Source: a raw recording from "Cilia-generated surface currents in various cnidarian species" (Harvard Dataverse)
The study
Live cnidarians of many groups (corals, anemones, corallimorpharians, zoanthids, octocorals, hydrozoans, scyphozoans, cubozoans, a staurozoan) were filmed with fluorescent tracer beads to survey water movement along body surfaces. There are usually three specimens or colonies per species, with no recorded treatments or controls.

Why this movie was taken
It is the recording of colony #1 of three of Xenia sp., a soft octocoral forming fleshy colonies of eight-tentacled polyps. A concentrated suspension of 63-75 um beads was applied at an unrecorded time. Single magnified colour view; beads are pink, red or orange dots. The archive lists red fluorescence lighting, but it looks like white light (inferred). Cilia are not labelled. 300 frames, 0.1001 s apart, cover 25.0 to 54.9 s of an 87 s video, chosen for a steady view; one frame in three kept, shrunk 2.25x. Scale and orientation are unknown, and glow enlarges beads. The animal may extend beyond the view. Beads can also move by sinking, leftover flow or the animal's own movements, and can stick in mucus; whole-view shifts or focus changes may come from the camera.

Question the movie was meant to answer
Do beads near the colony's surface move, and if so where, in which direction and how consistently, and could ciliary currents account for it?

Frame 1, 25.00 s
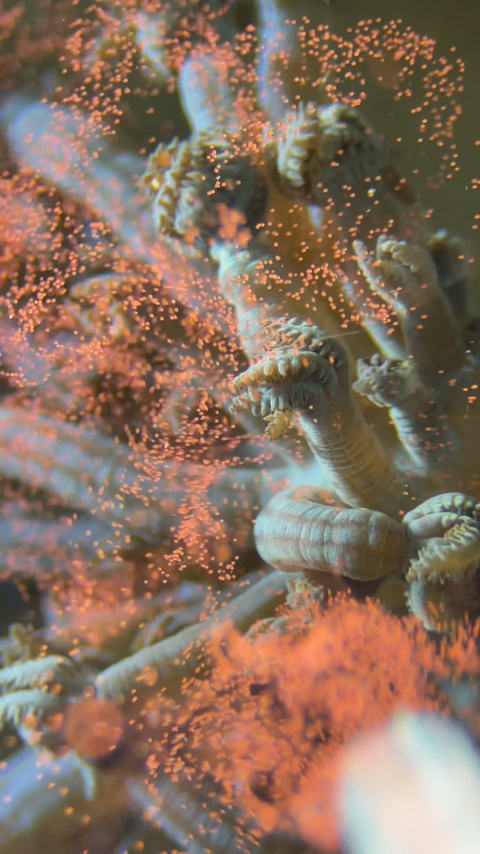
This is a *Xenia* colony, in which soft, hydrostatic polyps share a fleshy tissue base. Each polyp has a muscular column topped by a mouth and eight tentacles fringed with pinnules. In xeniids generally, symbiotic algae supply much of the nutrition, and in many species rhythmic tentacle pulsing stirs the water and aids gas exchange. Cnidarian epithelia also commonly carry cilia that can move water and mucus, and octocoral pharynges have a ciliated groove, the siphonoglyph. The beads test whether surface cilia drive a steady flow here; the cilia themselves cannot be seen.

Several polyps look partly contracted: their tentacles are curled into compact crowns with crowded pinnules, and some columns are bent and ringed with transverse wrinkles, as expected when longitudinal muscle shortens a water-filled tube. Handling or the bead dose may have provoked this, but a resting posture or part of a pulse is also possible.

Beads are dispersed among the polyps and massed in a dense cloud low in the view, where many are elongated as if moving fast during the exposure. That suggests bulk flow or sinking, perhaps from recent delivery, so ciliary transport cannot be inferred yet. It would require repeated, directed travel close to the tissue, distinct from the surrounding water.

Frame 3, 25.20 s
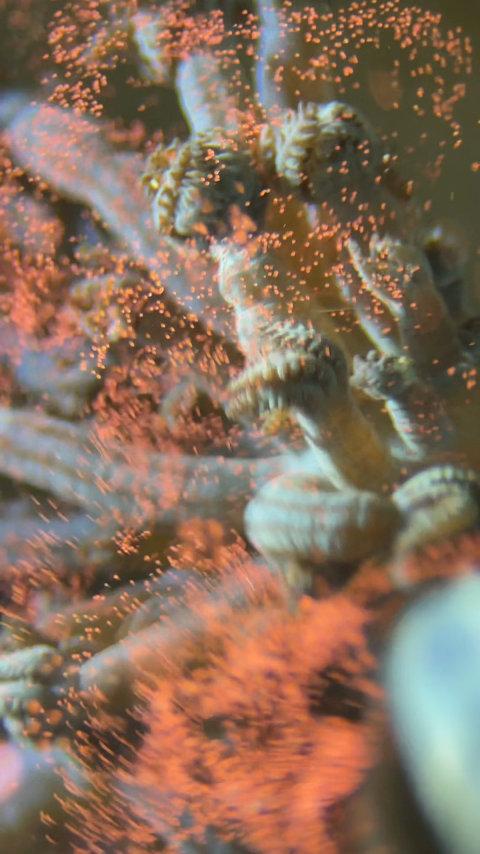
A sudden surge of water is sweeping through the lower part of the colony, and the polyps there are being pushed more than they are acting. Over 0.2 s a smooth, pale, out-of-focus body in the foreground shifts and rises beside the dense bead cloud, and the beads stretch into long streaks fanning away from it toward neighbouring columns. The bent column and the crown next to it shift and blur together, as expected for soft, water-filled tissue yielding to drag. The pale body may be a nearby polyp or a delivery tool; I cannot tell which.

Cilia are an unlikely driver: many streaks span several bead lengths in one short exposure, probably millimetres per second or more, and they extend well away from tissue. Beads around the upper polyps stay nearly point-like, so camera shake alone does not explain the streaks. The sharply visible crowns stay curled, with no open-and-close stroke, so their pulsing is not an obvious source either.

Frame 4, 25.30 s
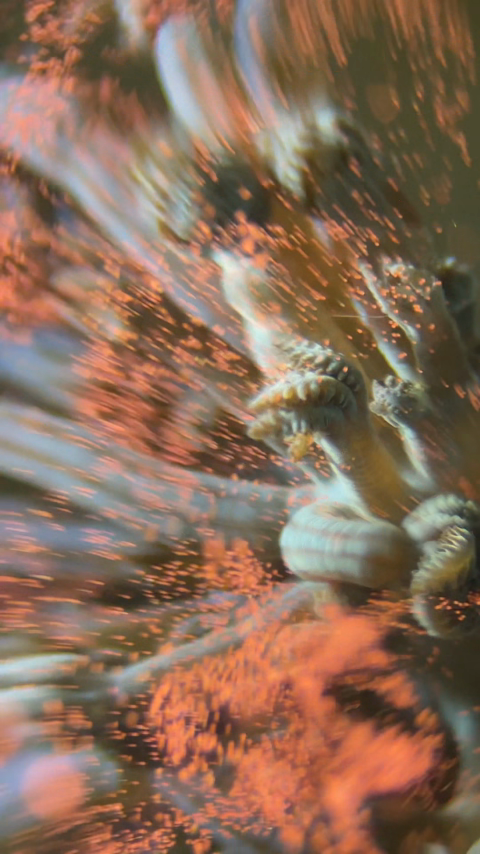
The polyps are probably not stroking or being swept colony-wide here; most of the apparent motion comes from a brief stretch of the whole view. Columns, crowns and beads smear together in one radial pattern, with far polyps shifted outward on opposite sides of the colony, and water drag would hardly move firmly attached tissue and free beads alike. The bent column and central crown are displaced too, so that displacement cannot be read as tissue yielding to a current.

The large pale body has left the lower foreground within 0.1 s. So fast an exit makes a delivery tool likelier than a self-moving polyp, though a polyp swept aside remains possible.

The dense bead cloud among the lower polyps may still carry its own flow, because its beads are massed and elongated differently from the radial smear. Single streaks do not give direction, and they fill open water away from tissue, so ciliary transport cannot be separated out here. The crowns that can be resolved stay compact, with no clear pulsing stroke.

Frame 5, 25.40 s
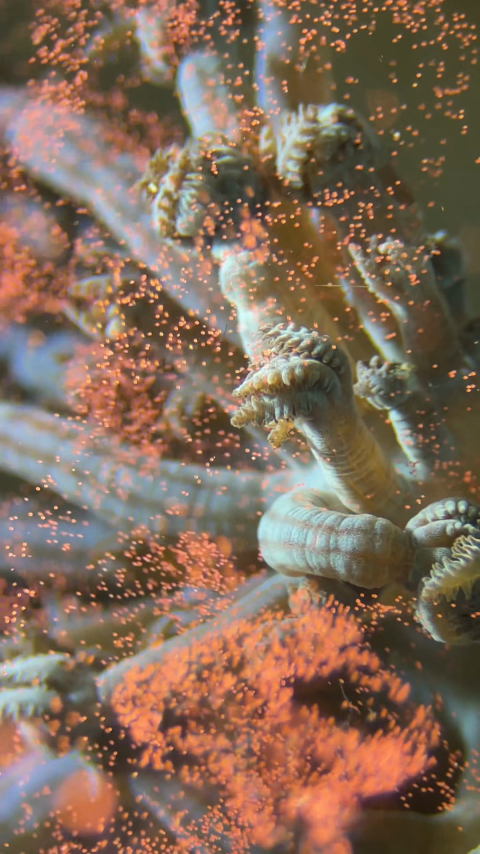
The polyps stay contracted as the view steadies. Columns and crowns that were displaced 0.1 s ago are sharp again and have returned close to their earlier places. A quick out-and-back shift of every polyp fits a transient change in magnification or camera position better than muscle contraction or a colony-wide surge.

The dense bead cloud among the lower polyps still seems to have motion of its own. Its beads remain elongated while those around the upper polyps are nearly round. Sinking or leftover flow from bead delivery is probable there; cilia cannot be singled out.

The upper crowns can now be resolved, and their tentacles are curled with crowded pinnules. Together with the ringed columns, this supports sustained contraction over a pulse, though 0.1 s is too short to rule out a slow one.

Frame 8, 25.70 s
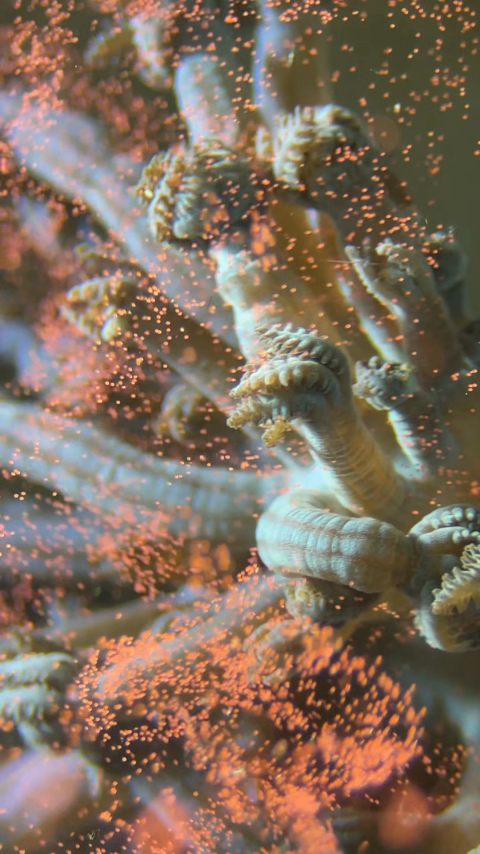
The water among the lower polyps is still carrying the bead cloud, while the polyps stay contracted and add no visible stroke. Over 0.3 s the dense cloud loosens and spreads: its outer side passes beyond the blunt end of the pale column it covered, and beads thin out beneath the bent column, uncovering a small tentacle crown and a folded surface there. The smaller patch above drifts outward too. Both travel much farther than the nearly stationary polyps, so camera motion cannot account for it.

Judged by bead size, the cloud's edge moves about a millimetre per second or more. Bead elongation differs across the cloud, from sideways on the outer part to steeper near the far side, suggesting a spreading, perhaps swirling, remnant of delivery flow. Surface cilia may contribute close to tissue, but beads in open water move along with those over the column, so no tissue-bound stream stands out.

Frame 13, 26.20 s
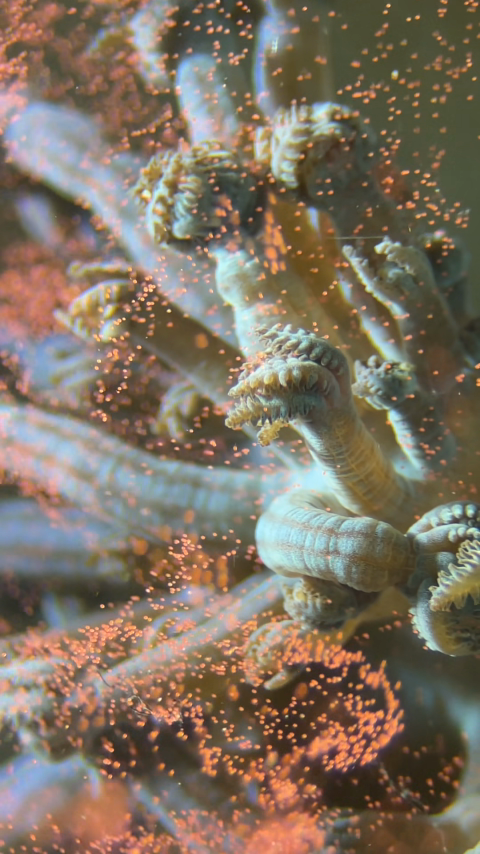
Leftover swirling of the water probably still dominates among the lower polyps, which remain contracted and add no visible stroke. Over 0.5 s the dense cloud beneath the bent column hollows into a curved band of beads around a sparse centre, exposing more of the small tentacle crown at its edge. The band's outer margin stops spreading and draws back slightly, while beads on the other side keep shifting outward over the pale column.

This modestly strengthens the swirl reading, since a jet can roll up into a vortex. Beads along the outer band stay elongated although the band itself shifts little, which would fit circulation along it; defocus could also stretch them, and individual beads cannot be followed well enough to decide. The loose patch beside the bent column drifts away from the cloud, so uniform sinking does not explain everything.

The band curves through open water rather than following one epithelium, so nothing yet points to ciliary transport.

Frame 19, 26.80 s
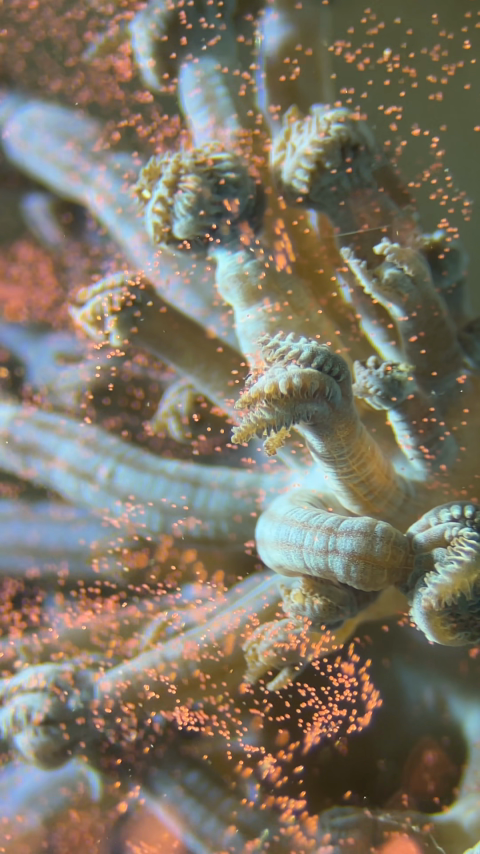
The leftover flow among the lower polyps is probably weakening and breaking up, while several upper polyps shift their crowns. The bead band keeps drawing back toward the small tentacle crown, by at least four bead widths in 0.6 s. That is at least about half a millimetre per second, because glow enlarges the beads used as a ruler, but it is still slower than the earlier spread. Its sparse centre fills in and the patch over the small crown thins, as expected from a decaying swirl, although beads leaving the focal plane would also thin it. The whole margin retreats through open water rather than along an epithelium, so cilia are still not singled out.

Higher up, the crown on the side column moves back toward its base, and an upper crown tips over, showing more pinnules. The bent column stays put, ruling out simple camera drift. These gradual movements could be muscular bending and shortening or passive sway. Tentacles stay curled, with no pulsing stroke.

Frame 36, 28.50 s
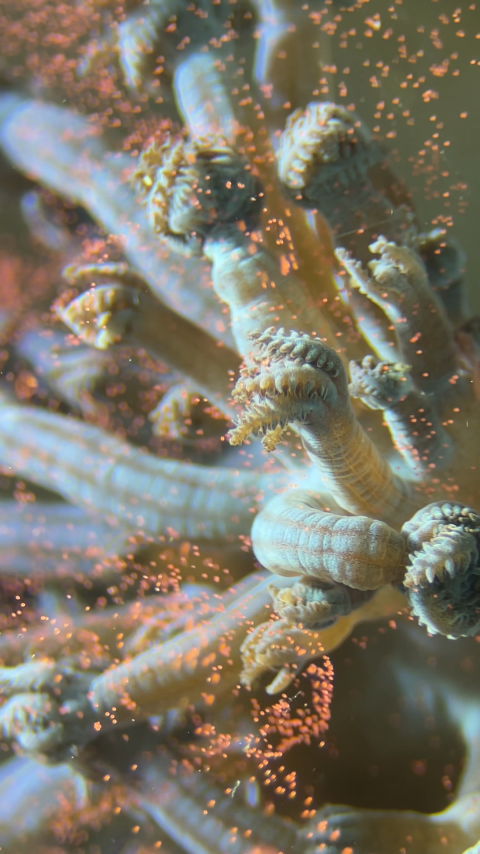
The flow through the colony is running down, while the polyps make slow postural adjustments of their own. The outer margin of the bead band keeps retreating toward the small crown but at roughly half its initial rate by the end, and the beads pack into a narrow hook. Beads around the upper polyps and over the pale columns stream outward, away from the colony base; those beyond the upper crowns slow from roughly 0.5 to 0.2 mm/s. Slowing fits viscous decay of delivery flow better than steady ciliary pumping.

A small bead cluster near the pale lower column also slows, and it crosses the column obliquely rather than following its surface. It therefore probably rides the remaining water motion, though weak ciliary transport could be hidden beneath.

The side-column crown swings outward again and parts into two lobes, while the crown beside the bent column rounds up. Because neighbours change differently, local muscular bending and curling is plausible, but passive sway could contribute. Neither makes a full pulsing stroke.

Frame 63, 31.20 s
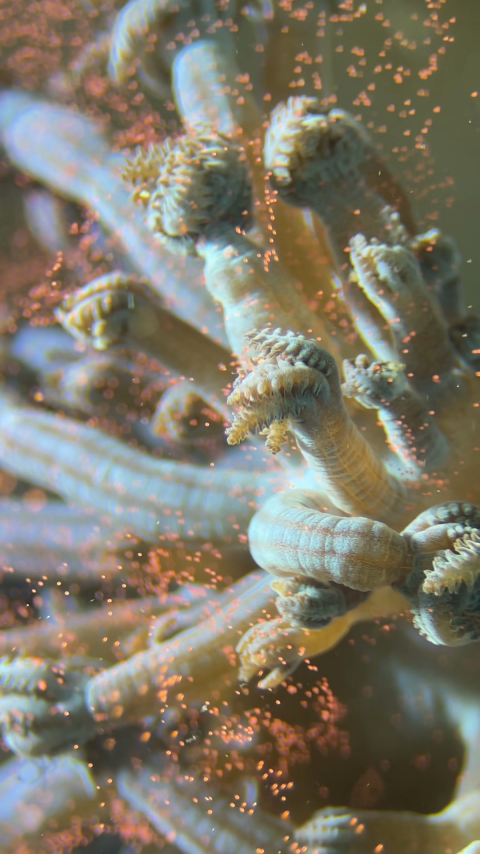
At least one *Xenia* polyp is now moving its tentacles actively, in what may be a partial pulse. In the small crown beneath the bent column, a projecting tentacle tucks inward within about 0.5 s, stays curled, then unfolds from about 29.8 s until it projects again. Its neighbouring column barely moves, so sway or camera drift fits poorly. Fast curling and slower return would suit muscle contraction followed by elastic or hydrostatic recovery, but one cycle does not establish rhythmic pulsing.

Other crowns do different things: the side-column crown closes its two lobes into one compact head, while the crown beside the bent column loosens and exposes a row of pinnules. This strengthens local muscular control over passive sway.

The bead hook stops retreating and breaks into a diffuse, blurred patch, consistent with dying flow plus sinking or drift out of focus. The moving tentacle may also have stirred it. No steady stream follows the epithelium, so ciliary transport remains undemonstrated.

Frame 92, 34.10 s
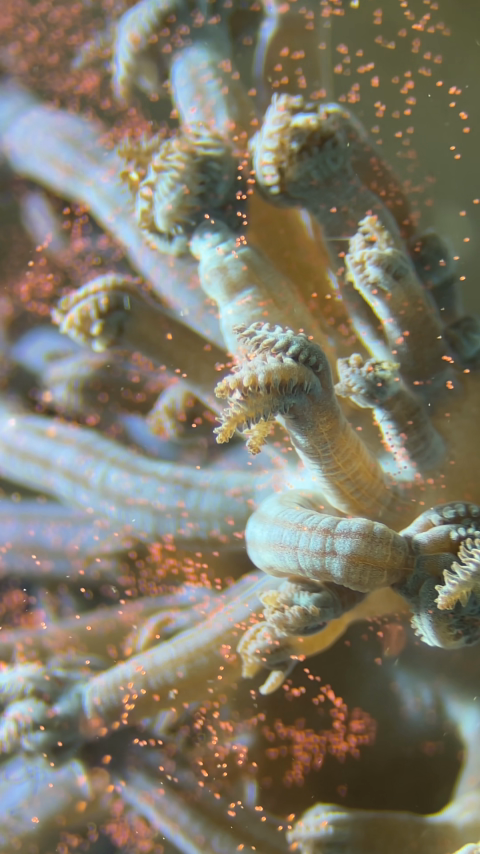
Several *Xenia* polyps are moving their tentacles without any colony-wide stroke, and one makes a whole-crown, pulse-like closure. On the polyp beyond the central crown, the spread tentacles fold into a compact head within about 0.5 s, by 31.6 s, then loosen only slowly and are still partly gathered at 34.1 s. Fast closing with slow reopening, above a nearly still column, fits muscle contraction followed by elastic or hydrostatic recovery.

The side-column crown lifts one lobe by about 32.2 s, then drops it abruptly at 33.0 s. This repeats its earlier parting and closing, but two partial movements are too few to establish a rhythm. The blurred crown on the pale lower column also raises and arches a tentacle before settling into separate lobes.

The bead cluster by that lower column now moves toward its crown, nearly parallel to the column, at probably a few tenths of a millimetre per second. This is the first motion that could fit ciliary transport along a polyp. However, larger defocused beads go the same general way more steeply, and others below the column move obliquely across it, so residual flow or sinking is at least as likely.

The bead hook reappears as a compact patch, so its earlier break-up was at least partly defocus.

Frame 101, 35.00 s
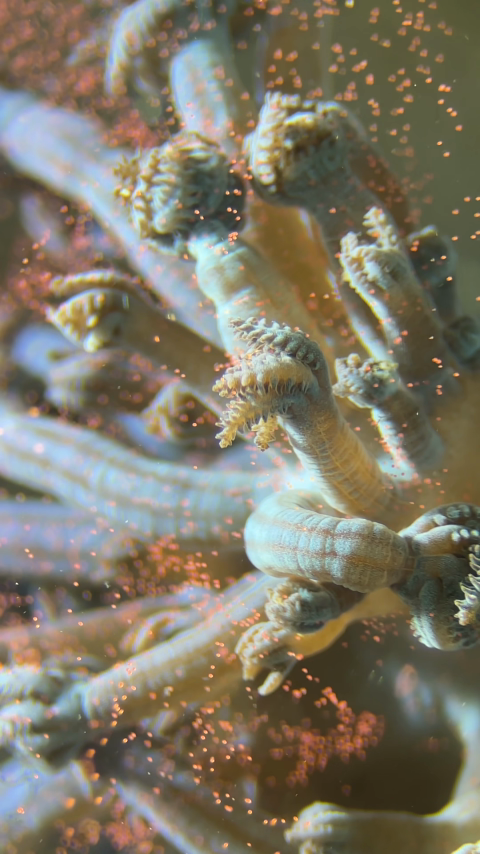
Several *Xenia* polyps keep adjusting their tentacles independently, again favouring local muscle control over a shared stroke. The small crown behind the projecting tentacle draws its loose lobes into a round head by about 34.6 s, baring more of its column, while the projecting tentacle itself stays extended. Meanwhile, the side-column crown raises one lobe off the rest, at least the second such lift since 31.2 s. This makes repeated partial opening more credible, but the timing is still too sparse to call it a pulse rhythm. An upper crown also rolls and rounds up, through bending or sway.

The bead patch now creeps outward, away from the small crown, by roughly one bead width, reversing its earlier retreat at about 0.1 mm/s. A large, defocused particle nearby moves several times farther across the view, steadily away from the bent column. Their different paths suggest residual flow, sinking or both at different depths. Because both are in open water, neither reveals a ciliary current along tissue.

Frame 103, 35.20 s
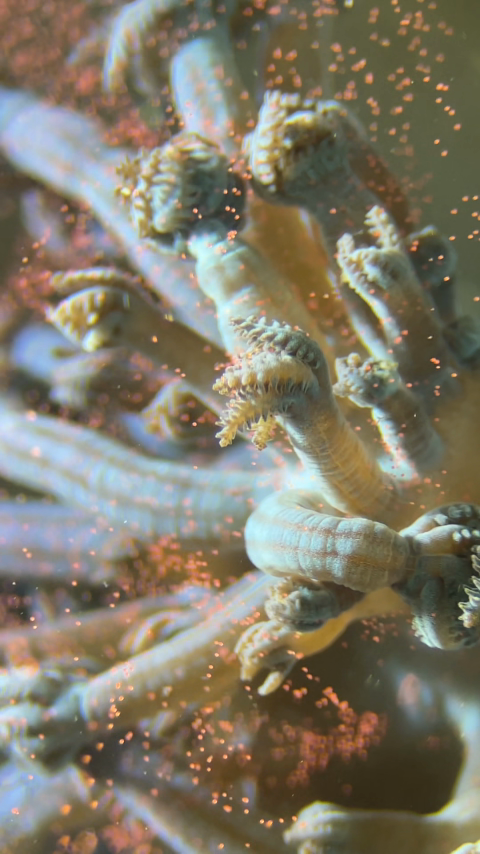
The *Xenia* polyps did nothing resolvable over this 0.2 s, and the water around them did not change course. Midway, columns, crowns and open-water beads all smear together along much the same slant, then return almost to their earlier places. Polyps flexing or a surge of water would not move tissue and free beads together like this and then restore both, so a brief camera jolt is the best explanation.

Beads around the upper crown and along its column neck keep nearly the same arrangement relative to the tissue. Any flow there is therefore too slow to show over this interval, or some of those beads are held in mucus. It neither supports nor excludes slow ciliary transport.

The crowns stay curled and the projecting tentacle stays extended, with no sign of a withdrawal response, though muscular contraction could take longer to appear. The side-column crown ends slightly displaced, too little to count as another lift.

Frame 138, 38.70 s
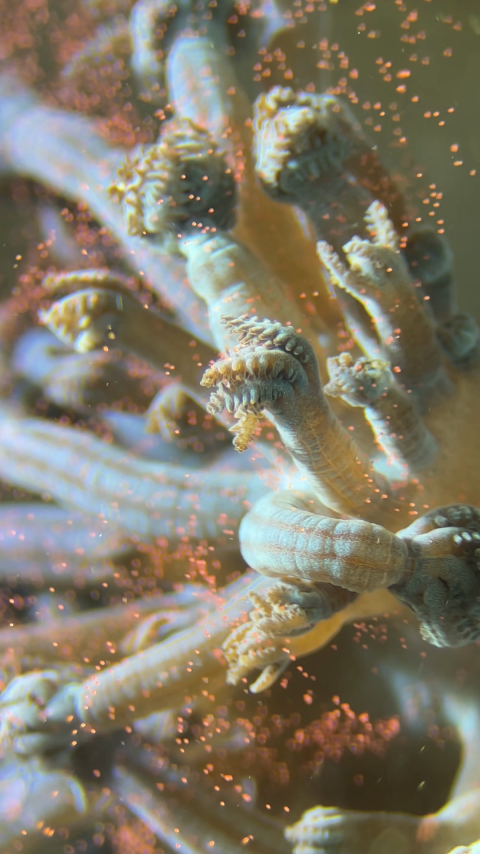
Two *Xenia* polyps are now repeating their own strokes, which strengthens the partial-pulse reading. In the small crown beneath the bent column, the projecting tentacle tucks inward by 35.8 s, stays curled for about half a second, then unfolds more slowly and projects again by about 37.5 s. This repeats the earlier quick curl and slow return some seven seconds later. The side-column crown drops its raised tentacle abruptly at about 36.5 s, 3.5 s after its last drop, then slowly lifts it again. Fast lowering and slow raising suggest that lowering is the muscular stroke.

Neighbours keep their own timing. The crown behind the projecting tentacle loosens into finger-like lobes and stays open, while the crown beside the bent column raises a pinnule-lined tentacle, then withdraws it from about 37 s.

The tuck barely displaces beads next to that tentacle, weakening my suggestion that it stirred the hook at 31.20 s. The bead patch creeps outward at just under 0.1 mm/s. The large defocused particle keeps a nearly constant speed, favouring sinking of an aggregate over decaying flow. Beads in open water beside the upper polyps stream steadily past them at about 0.2 mm/s or more. None of these follows tissue closely enough to show ciliary transport.

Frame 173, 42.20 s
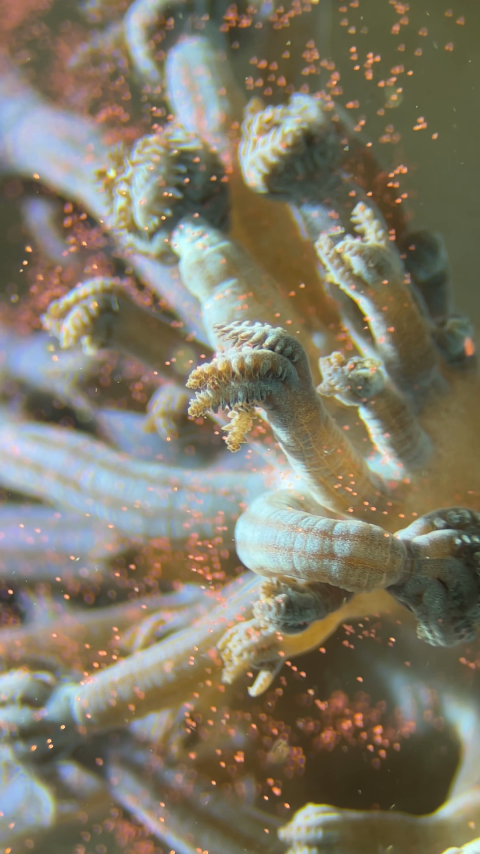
One *Xenia* polyp repeats a pulse-like stroke involving several tentacles together. On the polyp beyond the central crown, the spread tentacles start drawing together by 39.3 s, fold into a compact head by 39.9 s and stay closed past 40.4 s. They then unfold more slowly, nearly regaining their spread by 42.2 s. Its column barely bends, so muscle contraction followed by elastic or hydrostatic recovery fits better than sway. The previous closure was about 8 s earlier, much longer than the roughly 2.3 s cycle, with a 0.6 s closing stroke, measured in fully pulsing *Xenia umbellata* [PMC12377810].

The side-column crown drops its raised tentacle at about 41.6 s, some 5 s after its last drop. The crown behind the projecting tentacle again draws its lobes into a round head by about 41 s, while the projecting tentacle itself stays out. Even close neighbours are not synchronized.

Beads in open water beside the pulsing polyp keep streaming at about 0.2 mm/s before, during and after its closure. This partial stroke therefore adds no resolvable jet, and the stream does not pulse with it. The bead patch only loosens and blurs in open water, so ciliary transport remains undemonstrated.

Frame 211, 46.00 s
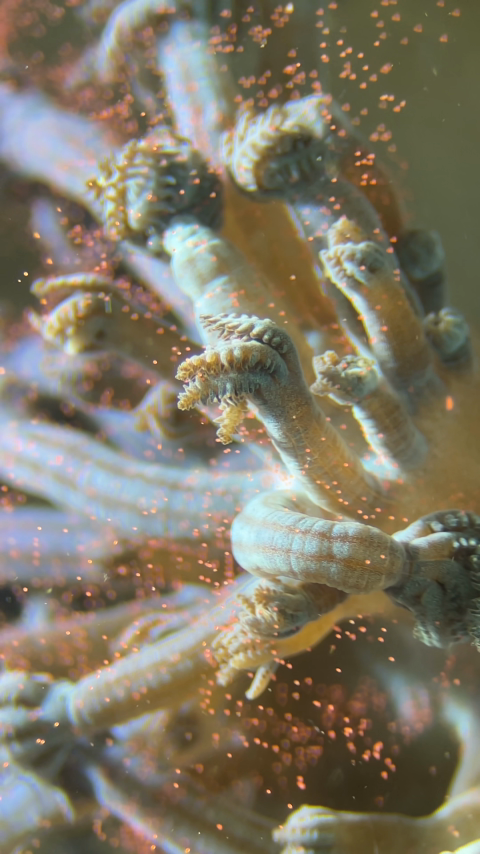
The *Xenia* colony keeps pulsing polyp by polyp, and the water near it has begun to drift toward the colony base. The polyp beyond the central crown stays spread until about 44.7 s, then folds its tentacles into a compact head by 45.4 s and holds them there. Its last closure was about 5.5 s earlier, and again the column barely bends, favouring muscle contraction over sway. The side-column crown raises one tentacle by 43.5 s, drops it by 44.1 s and has raised it again by 46.0 s. Its drops now have gaps of about 3.5, 5 and 2.5 s, too uneven for a regular rhythm.

Over the pale columns on the far side of the bent column, beads that had almost stopped now move inward along the columns. The faster ones speed up from about 0.15 to 0.25 mm/s while the bent column barely moves. A flow that strengthens this way is not a decaying remnant of delivery. Cilia could contribute, but beads in the gaps between columns drift too, so wider inflow, for example drawn by pulsing, is also possible.

Beads beside the stroking crowns show no obvious jet. The bead patch spreads and partly sharpens in open water. A larger particle drifts toward the colony base at a nearly constant rate, which fits sinking or slow flow.

